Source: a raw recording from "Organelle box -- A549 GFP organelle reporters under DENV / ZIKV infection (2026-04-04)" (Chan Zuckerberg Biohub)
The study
Live A549 human lung adenocarcinoma cells, each well carrying one GFP-tagged organelle marker, were imaged in 3D every 6 h on a spinning-disk confocal under three conditions: uninfected, Dengue virus and Zika virus. The collection allows organelles and cell shape to be compared across conditions. This marker was filmed in one well per condition, and fields of one well may overlap, so they are not independent replicates.

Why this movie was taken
It is one field of the Zika-virus well (A6), not chosen for what it shows. Left: GFP-tagged PNPLA2, a marker for lipid droplets, as a maximum projection that may not span the whole cell depth (gamma 0.7, fixed contrast; the brightest parts can saturate). Right: label-free phase of the same field, one plane. No channel shows which cells are infected. There are 5 frames, at 0, 6, 12, 18 and 24 h after the first; filming began a few hours after virus was added, exact delay and dose not given. Scale 0.352 µm per pixel. Cells can move, divide or detach unseen between frames. Bleaching, drift and focus are uncorrected.

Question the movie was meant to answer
Do the PNPLA2-GFP signal and the cells' number, shape or appearance change over 24 h in a Zika-virus-treated well, and if so, how?

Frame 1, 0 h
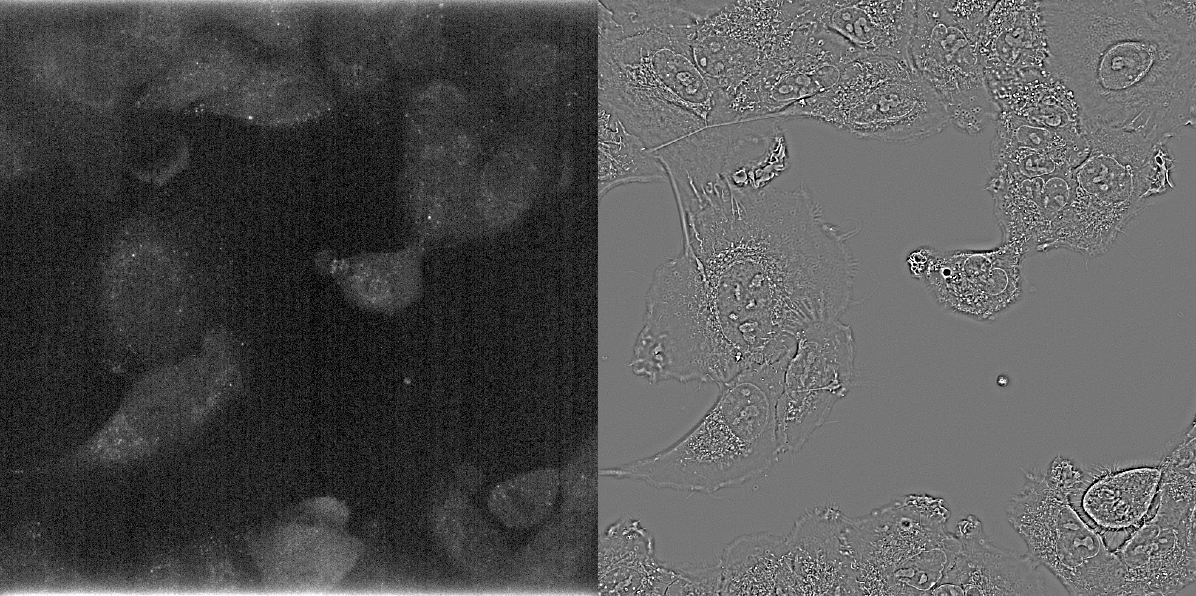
These A549 lung carcinoma cells carry GFP on PNPLA2 (ATGL), the lipase that starts triglyceride breakdown at the lipid droplet surface. From other work, it is activated by the cofactor CGI-58 and restrained by G0S2, and the fatty acids it releases can feed mitochondrial oxidation. Flaviviruses replicate on remodelled ER membranes and draw on host lipids, but their effect on droplets is not uniform: dengue degrades them (PMC11377701), whereas in neural cells Zika increased droplets and lowered ATGL by 48 h (PMC9992922). So the experiment asks whether the lipase's pattern and the cells' health change as infection proceeds, without a direction being certain for A549.

At this first time point, a few hours after virus addition, most cells look viable: they are flat and attached, with clear nuclei and nucleoli and granular perinuclear cytoplasm, and they form islands around a cell-free gap. One very large cell spreads into the gap with a broad, fringed margin. PNPLA2-GFP is dim and mostly diffuse, with sparse puncta; in the tapered cell below the large one, they cluster in the granule-rich cytoplasm beside the nucleus. The puncta are probably lipase on droplets, the haze probably cytosolic or ER-associated protein. Expression varies between cells. A few compact, ragged bodies may be dying cells or remnants, and one sharply outlined cell in the lower island may be thicker or partly rounded. Neither identifies infection, and this is no pre-infection baseline.

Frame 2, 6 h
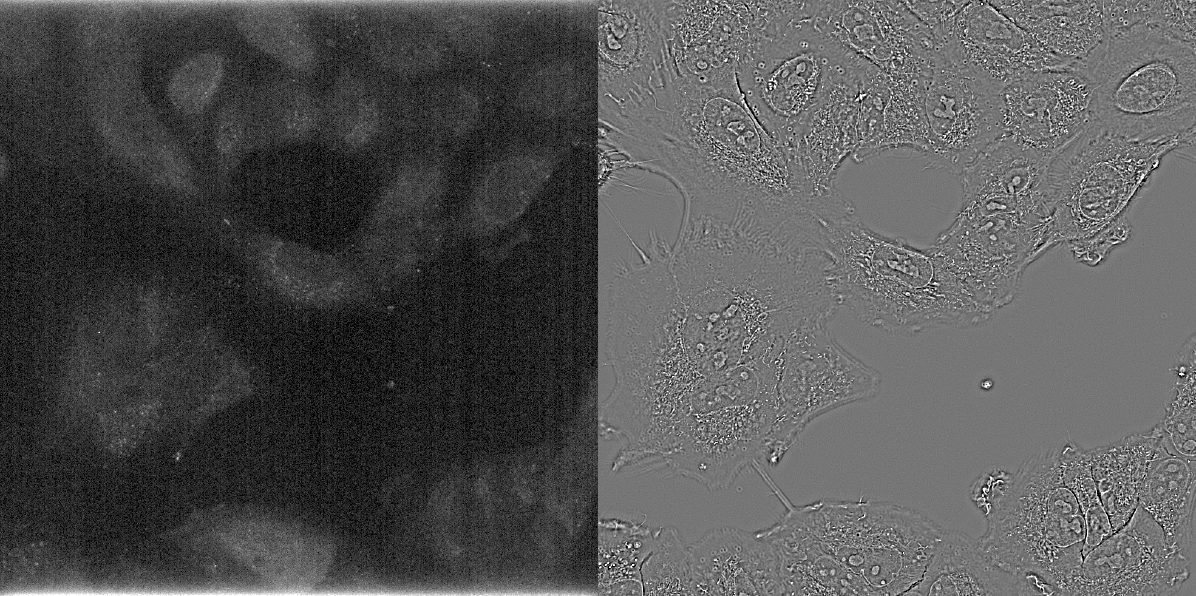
The A549 cells are still migrating and spreading, with no field-wide rounding or loss that would suggest virus-induced killing. The upper island has advanced into the gap, and cells now curve around a smaller, rounded opening. The arm enclosing it includes a spread cell that may be the compact cell at the island's tip at 0 h, though six hours is too long to be sure. The tapered cell has drawn in against the very large cell, and a thin strand, probably a retraction fibre or tether, links this group to the lower island. Actin-driven protrusion and cell contacts probably drive these changes. The sharply outlined cell is no longer distinct among flat neighbours; it may have respread, moved or divided.

PNPLA2-GFP remains dim and mostly diffuse, with fine puncta beside the nucleus in the arm cell. Bright puncta look sparser, perhaps because less lipase sits on droplets, but focus or bleaching could explain this. Neither lipolysis nor infection can be inferred yet.

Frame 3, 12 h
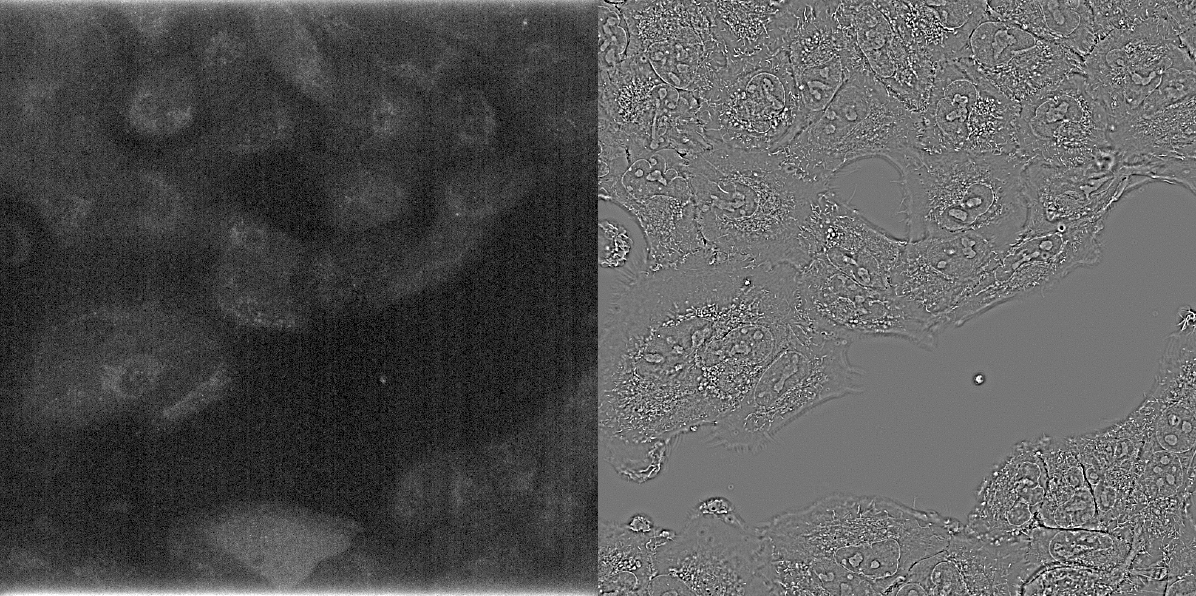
Over these 6 h the A549 cells have kept migrating and closing gaps, so the sheet still shows no widespread death. The upper-island cells have narrowed the enclosed opening and packed more tightly, and the strand to the lower island is gone, probably retracted or broken. A round, granular cell now sits in the small gap at the large cell's upper edge; it could be mitotic, loosely attached or dying. A few ragged bodies persist.

PNPLA2-GFP has become less uniform: in several cells it now forms grainy arcs or rings, roughly 8 to 13 µm across. The clearest, in the very large cell's group and in the bridging arm, do not encircle the nucleus. They border a granule-rich zone of cytoplasm beside it, and in some upper cells this zone sits in a hollow of the nuclear outline. A cell of the arm also has a row of puncta near its margin, among refractile granules. The lipase is probably on droplets or ER-associated membranes gathered around the cell centre. Zika concentrates ER into large juxtanuclear replication compartments in other cells (PMC10754076), but an ordinary Golgi and centrosome region could also push droplets into a ring, and focus, thickness or nutrient state may contribute. One lower-island cell remains bright and diffuse, so the change is not uniform, and infection cannot be assigned.

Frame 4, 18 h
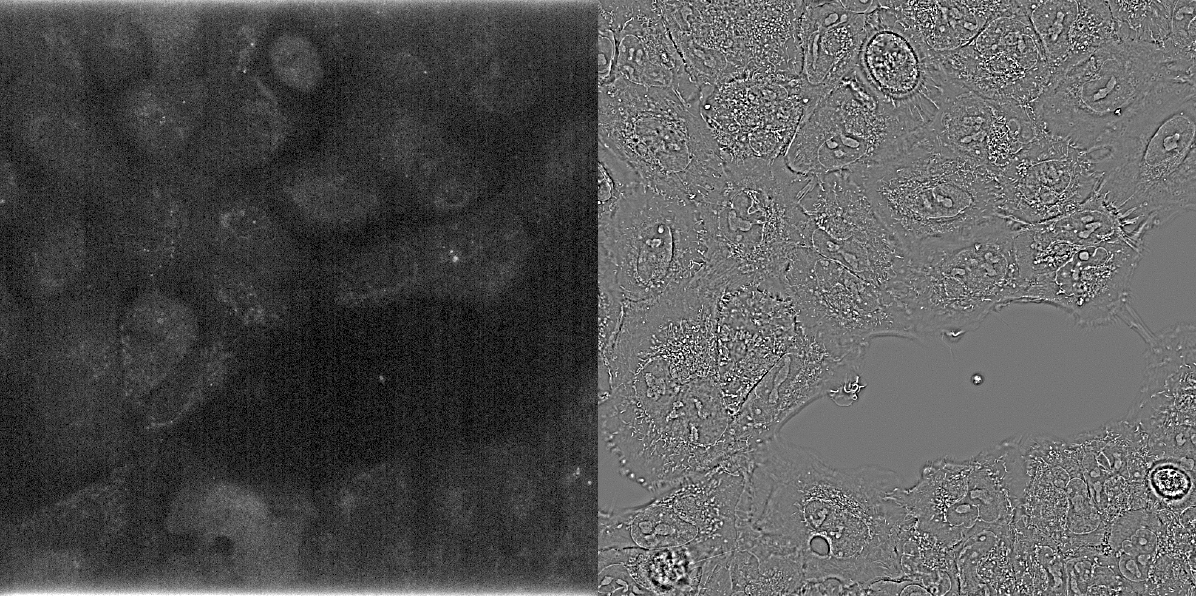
The A549 sheet is still closing: the upper island's enclosed opening has filled, the gap above the very large cell has gone, and that cell's group now meets the lower island. The remaining free space is nearly enclosed, with a thin strand bridging its far side. Cells now cover nearly nine tenths of the field, up from about three quarters at 12 h. Protrusion, spreading and possibly division could each contribute, and this argues against widespread killing so far.

Three rounded, granular cells now stand out. The uppermost has a smooth outline with radiating fibres beside it, suggesting mitotic rounding, though no chromosome plate is clear; early death or detachment remains possible for each.

PNPLA2-GFP remains dim, and the ring in the large cell's group is no longer distinct; a thick, granule-packed cell edged with puncta now lies in that group. The pattern has not vanished, though: an arm cell still has a ring around the granular zone that presses into its nucleus, where one was seen at 12 h, and another cell of the upper island shows a second small ring. The arrangement can therefore probably last for hours in one cell while it is lost or hidden in another. Small puncta and short rows persist, probably droplet-bound lipase. The bright lower cell contains a round body that excludes GFP, probably a vacuole or engulfed material. Zika causes vacuolation in some cells, but one such body does not identify infection.

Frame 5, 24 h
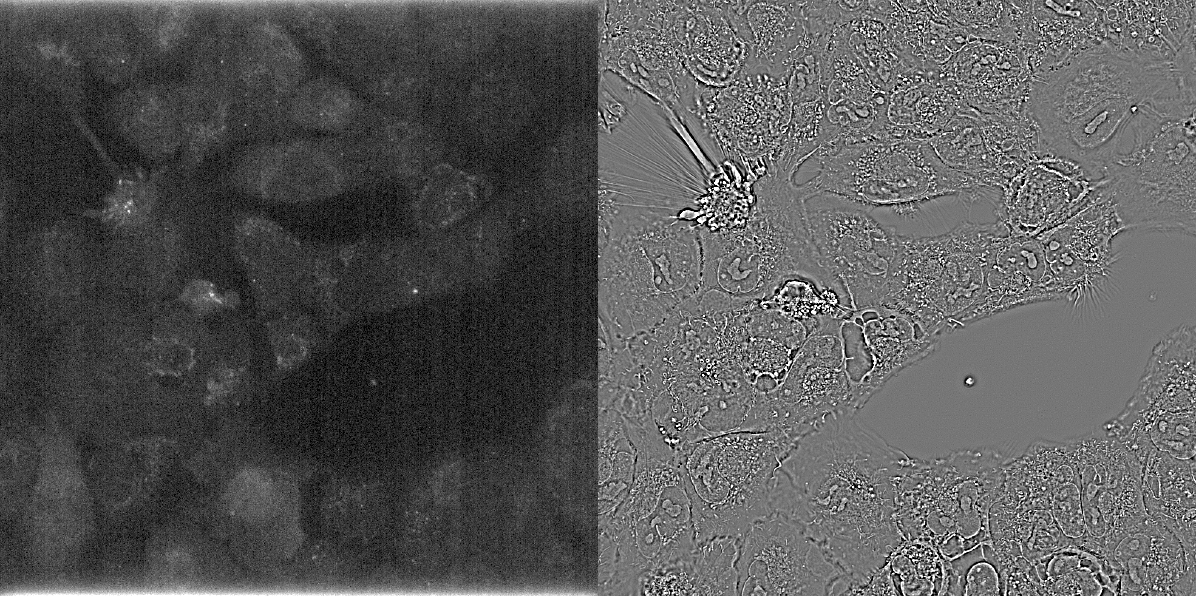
Some A549 cells are now contracting and losing their hold, the clearest sign of cell stress so far, although most remain flat and attached. In the upper-left sheet, one cell has collapsed into a refractile, lobed body, trailing a thick strand and many fine retraction fibres across newly bare substrate. A second compact, refractile cell sits just above the very large cell's group. A slit has opened in the upper island and a smaller space beside a granular cell near it, so closure has reversed locally, while overall cell cover has barely changed. Both compact cells are probably dying or detaching; their brighter PNPLA2-GFP may largely reflect cytoplasm packed into a thicker body. In other work, A549 cells given Zika began rounding about a day after infection (PMC9431523), so the timing would fit.

PNPLA2-GFP forms its sharpest grainy rings yet in several cells that are still attached. Two of the clearest, about 9 to 12 µm across, again enclose a granule-packed zone beside the nucleus, and a GFP-free, vacuole-like body abuts one of them; in a thick, sharply outlined cell the signal instead follows the cell body's edge. The lipase probably sits on droplets or ER membranes crowded around the cell centre. A Zika-induced ER compartment with vacuolation would fit, but cells in the uninfected well also form fainter rings beside the nucleus, and one there retracts onto fibres. The fate of the 18 h rounded cells is unclear. Without an infection marker, none of this can be assigned to virus.

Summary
PNPLA2 (ATGL) starts triglyceride breakdown at lipid droplet surfaces. Zika replicates on remodelled ER and draws on host lipids, so lipase distribution and cell health could both change during infection.

At 0 h these A549 cells form flat, attached islands around a gap, with dim, mostly diffuse PNPLA2-GFP and sparse puncta, probably lipase on droplets. From 6 to 18 h the cells migrate and spread, joining islands and filling the upper opening, probably by actin-driven protrusion and perhaps division.

At 12 h the lipase forms grainy arcs and rings in several cells. The clearest enclose a granule-rich zone beside the nucleus, not the nucleus itself, and probably mark droplets or ER membranes gathered at the cell centre. At 18 h the ring in the large cell's group is lost, but an arm cell still has one. Three rounded cells appear; one may be mitotic.

By 24 h one upper-left cell has collapsed onto retraction fibres, another is compact and refractile, and a slit has reopened in the sheet. PNPLA2 rings are sharpest now, some beside coarse granules or vacuole-like bodies. Most cells remain flat and attached.

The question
Partly. PNPLA2-GFP stays dim but changes pattern, from mostly diffuse with sparse puncta (0 and 6 h) to rings and arcs beside the nucleus in some cells (12 and 18 h), sharpest in a few at 24 h. The change is not uniform. Bright puncta thin out from 0 to 12 h, but they also do so in fields of the uninfected well, so this is no sign of infection. Median signal in the cells shows no trend; no overall gain or loss can be claimed with bleaching and focus uncorrected.

Cells cover about 62% of the field at 0 h and 87 to 89% at 18 and 24 h, without field-wide loss; individual cells were not counted. Uninfected fields close at least as far. Shape changes most at 24 h, with collapse, compaction and vacuole-like bodies in a minority. Coarse, high-contrast texture then covers more of this and two other Zika-well fields than of three uninfected fields, which hints at extra stress. With one well per condition, uncorrected focus and no infection label, it cannot be attributed to Zika. Uninfected cells also form fainter rings beside the nucleus.

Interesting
1. The clearest PNPLA2 rings, about 8 to 13 µm across, border a granule-packed zone that in some cells presses into the nucleus. Zika gathers ER into large juxtanuclear replication compartments in HeLa cells (PMC10754076), which might push droplets to their rim; an ordinary Golgi and centrosome region could do the same, and uninfected cells show fainter versions. Confidence is moderate for the location, low for the cause. Co-image ER, Golgi, a neutral-lipid dye and viral envelope protein or dsRNA, in infected and uninfected wells.

2. One or more lower-island cells keep bright, diffuse PNPLA2-GFP with few resolved puncta; at 18 h one surrounds a round GFP-excluding body. High expression, few droplets or lipase held off droplets could explain the haze; a vacuole or engulfed cell could explain the body. Bright, diffuse cells occur in the uninfected well too, so variable expression is likely. Confidence is low. Load oleate, stain droplets, and label lysosomes and membranes.

3. At 12 and 18 h, PNPLA2 puncta form rows near some cell margins. Droplets might be aligned along the cytoskeleton or confined at cell edges. Confidence is low to moderate. Image droplets and microtubules every few minutes, with and without nocodazole.

